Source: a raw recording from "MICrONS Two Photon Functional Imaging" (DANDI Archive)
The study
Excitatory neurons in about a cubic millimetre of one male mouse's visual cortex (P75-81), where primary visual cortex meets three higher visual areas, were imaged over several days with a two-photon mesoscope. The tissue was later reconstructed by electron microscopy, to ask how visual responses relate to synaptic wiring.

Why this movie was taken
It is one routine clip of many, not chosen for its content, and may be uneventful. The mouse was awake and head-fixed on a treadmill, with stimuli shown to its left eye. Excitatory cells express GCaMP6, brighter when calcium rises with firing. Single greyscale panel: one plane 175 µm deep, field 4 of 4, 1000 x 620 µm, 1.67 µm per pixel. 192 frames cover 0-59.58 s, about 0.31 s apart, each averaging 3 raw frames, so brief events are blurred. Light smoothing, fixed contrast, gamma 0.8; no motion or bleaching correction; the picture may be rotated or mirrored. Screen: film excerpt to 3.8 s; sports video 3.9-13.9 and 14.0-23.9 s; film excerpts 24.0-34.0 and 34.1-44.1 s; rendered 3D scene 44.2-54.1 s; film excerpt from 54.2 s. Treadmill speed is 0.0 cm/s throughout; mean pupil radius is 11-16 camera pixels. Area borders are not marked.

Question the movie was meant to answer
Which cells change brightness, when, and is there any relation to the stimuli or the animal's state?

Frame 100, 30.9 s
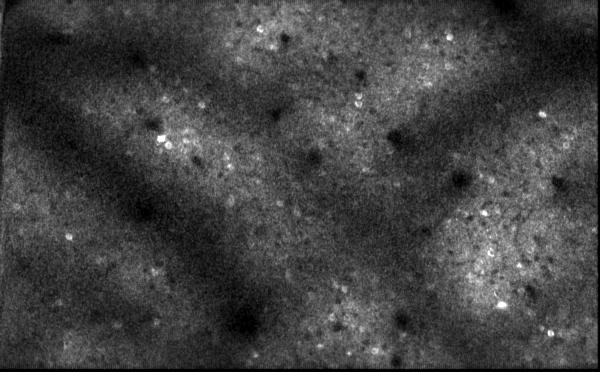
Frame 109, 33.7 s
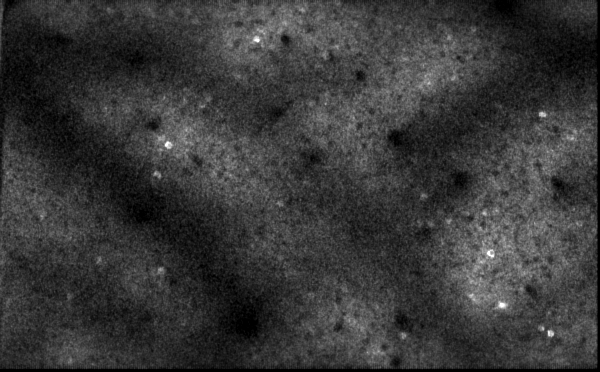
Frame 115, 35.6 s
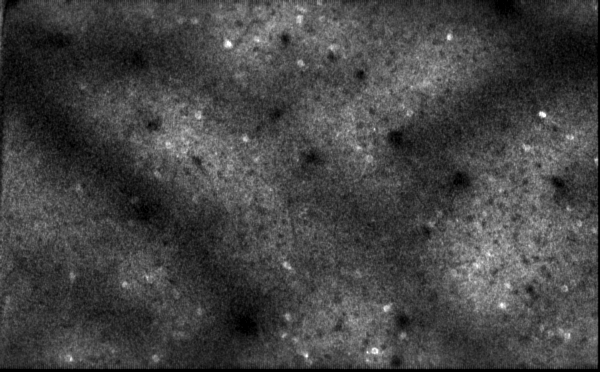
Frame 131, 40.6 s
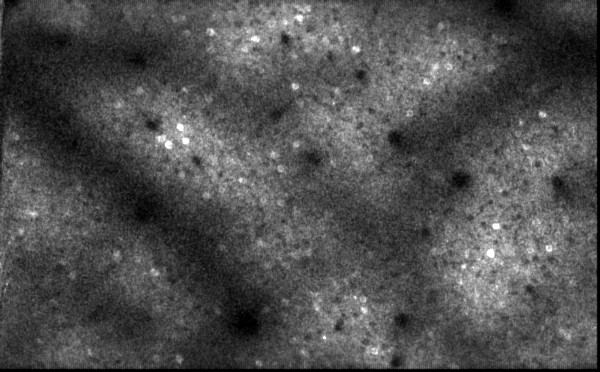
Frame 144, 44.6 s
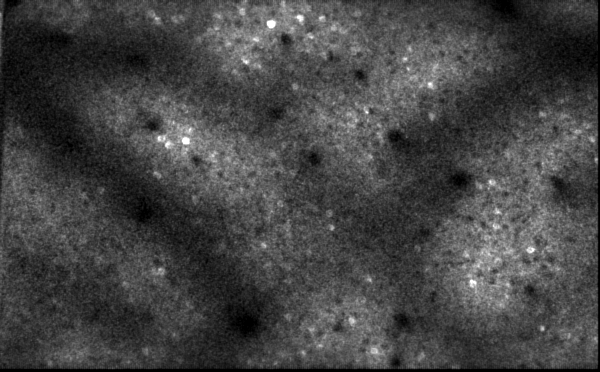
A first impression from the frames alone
One cell joins successive shared events across three clips, repeatedly switching between filled soma and open ring. A soma at one position is a C-shaped ring at 28.7-30.9 s, filled at 32.1 s, a ring at 33.7-34.0 s, filled at 37.4 s, a ring at 39.0 s, filled at 40.6 s and a ring again at 47.4-50.2 s. The notes link the last two episodes, but the matching position suggests that the ring from the preceding film is the same cell. It therefore takes part in events during two films and a rendered scene, while it is not conspicuous in the displayed frames of the 18.4-20.6 s burst. It may be strongly coupled to some kinds of population event but not others. High coupling in other studies has been linked to dense local input, which the matched electron microscopy could test here.

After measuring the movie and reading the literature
One neuron's ring look mostly tracks its brightness
One nerve cell in mouse visual cortex lit up during three successive video clips; its flips between open ring and filled disc mostly follow how bright it is, helped by the display's cut-off, and whether it is specially tied to shared activity cannot be settled from one minute.

First, what could not be tested or went against me. The fully filled frames are clipped at the display ceiling, so their true shape is unknown. No full recording, clip repeats or EM match were available. My first test of ring versus filled was partly circular, because the fitted amplitude included nuclear pixels; I repeated it from the rim alone, and strict proportionality failed.

What is seen: one soma at x=490, y=253 alternates between ring and disc as the reader described, without image motion or repeated frames. In 3 of 3 clips the activity sits within about one pixel, and ring-episode profiles correlate at 0.75-0.94. It is faintly visible, not absent, at frame 60.

The switching mostly follows brightness. Rim amplitude predicts the nuclear area at r=0.94 in 176 of 192 frames, and within each of the three clips, with no detectable lag. But the nuclear area brightens more than linearly: 27 bright frames average 12% above prediction from 149 dimmer ones, and the quadratic term is six standard errors from zero. Rim clipping may cause this; nuclear indicator or out-of-focus cytoplasm may contribute. None of these was separated.

Its relation to the population depends on the measure. By level over the whole clip it is ordinary: r=0.04, above 119 of 397 positions. By timing of rises it is higher: 0.21, above 325 of 397, and after the first 12 s 0.27, above 371 of 397, beyond every circular shift. Around 8 field peaks its mean change also exceeds all shifts, but it rises clearly at only 3, and not at the largest one (3.1 s). These windows are post hoc, and 144 of 397 positions pass a coupling test anyway, so a normal member of a broad spread remains most likely. I did not separate regional from field-wide events for its rises, so the reader's event-selective reading is open rather than shown. Taking part in several clips is common: 36% of positions match or exceed it.

Three-frame averaging can blur the timing of rises, and the fixed contrast ceiling helps produce the filled look; neither would create five separate main rises at one place. A one-minute excerpt cannot give average coupling.

In the one other movie opened, the same vessels are visible but this cell cannot be matched. The passages of the source paper I searched do not mention population coupling. The nearest known result is nucleus-excluded versus nucleus-filled GCaMP somata (PMC9699699); what is left is one reversible, brightness-related instance.

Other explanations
(1) Strong or event-selective coupling. For: after the first 12 s level coupling is 0.41 (311 of 397 lower) and rise coupling 0.27 (371 of 397 lower), both exceeding every circular shift; over 24-54 s rise coupling is 0.24 (356 of 397 lower, p=0.012). The mean change around 8 field peaks exceeds all 176 shifts. Against: it rises by >0.1 at only 3 of 8 peaks (29.3, 36.2, 49.0 s; shifted mean 1.5 of 8); not at 3.1, 10.3, 19.0, 42.7 or 53.0 s; its 31.5 s rise comes off a field rise (43rd slope percentile); level coupling over 24-54 s is 0.17, p=0.17. Windows were chosen after seeing the data. I did not separate regional from field-wide events for the rises. Likelihood 0.2.
(2) Several adjacent cells. Against: centroids within about 1 px and profile correlations 0.75-0.94 in ring episodes. Filled frames correlate less, so a small out-of-plane contribution is not excluded. Likelihood 0.06.
(3) Clip content drives it. Main rises come 4.4, 7.5, 2.1, 5.5 and 3.2 s after clip onset, so not onset-locked; no clip repeats here, so untested. It may coexist. Likelihood of a contribution 0.5.
(4) Axial movement. Against: nearby dark somata stay visible. No z-measure in the movie. Likelihood 0.05.
(5) Slow nuclear calcium. Against: lag 0.05 frame, within error; 0.31 s frames limit this. Likelihood 0.07.

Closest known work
Nearest: PMC9699699 (opened, keyword passages): GCaMP somata divided into nucleus-excluded and nucleus-filled by a nuclear/cytoplasmic ratio of 0.8. Same: excluded versus filled appearance. Differs: there filling is an accumulation over weeks; here it reverses within 0.3-3 s with brightness. Left as new: only this one cell's instance.
PMC7224697 (opened, keyword passages): broad population coupling, related to local synaptic input, citing Okun et al. 2015 (not opened). Same: the measure and its spread. Differs: model and Allen data.
PMC11981947 (opened, keyword passages): like-to-like wiring in the MICrONS data by signal correlation; none of the returned passages concerned population coupling.
PMC5519560 (abstract only): neuropil signals coherent across mouse V1, relevant to field-wide swings.

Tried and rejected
First amplitude fit as evidence for linearity: partly circular, replaced by a check, which rejects strict linearity. Finding the cell in scan 4: not matchable. Outer annulus as reference: outside the soma, uninformative. Ring-to-filled survey: 9 of 397 positions passed the dark-nucleus criterion, 3 of 9 filled at peak; too few to give a rate. Activity in three clips as rare: at z>3, 36% of 397 positions are active in as many or more.

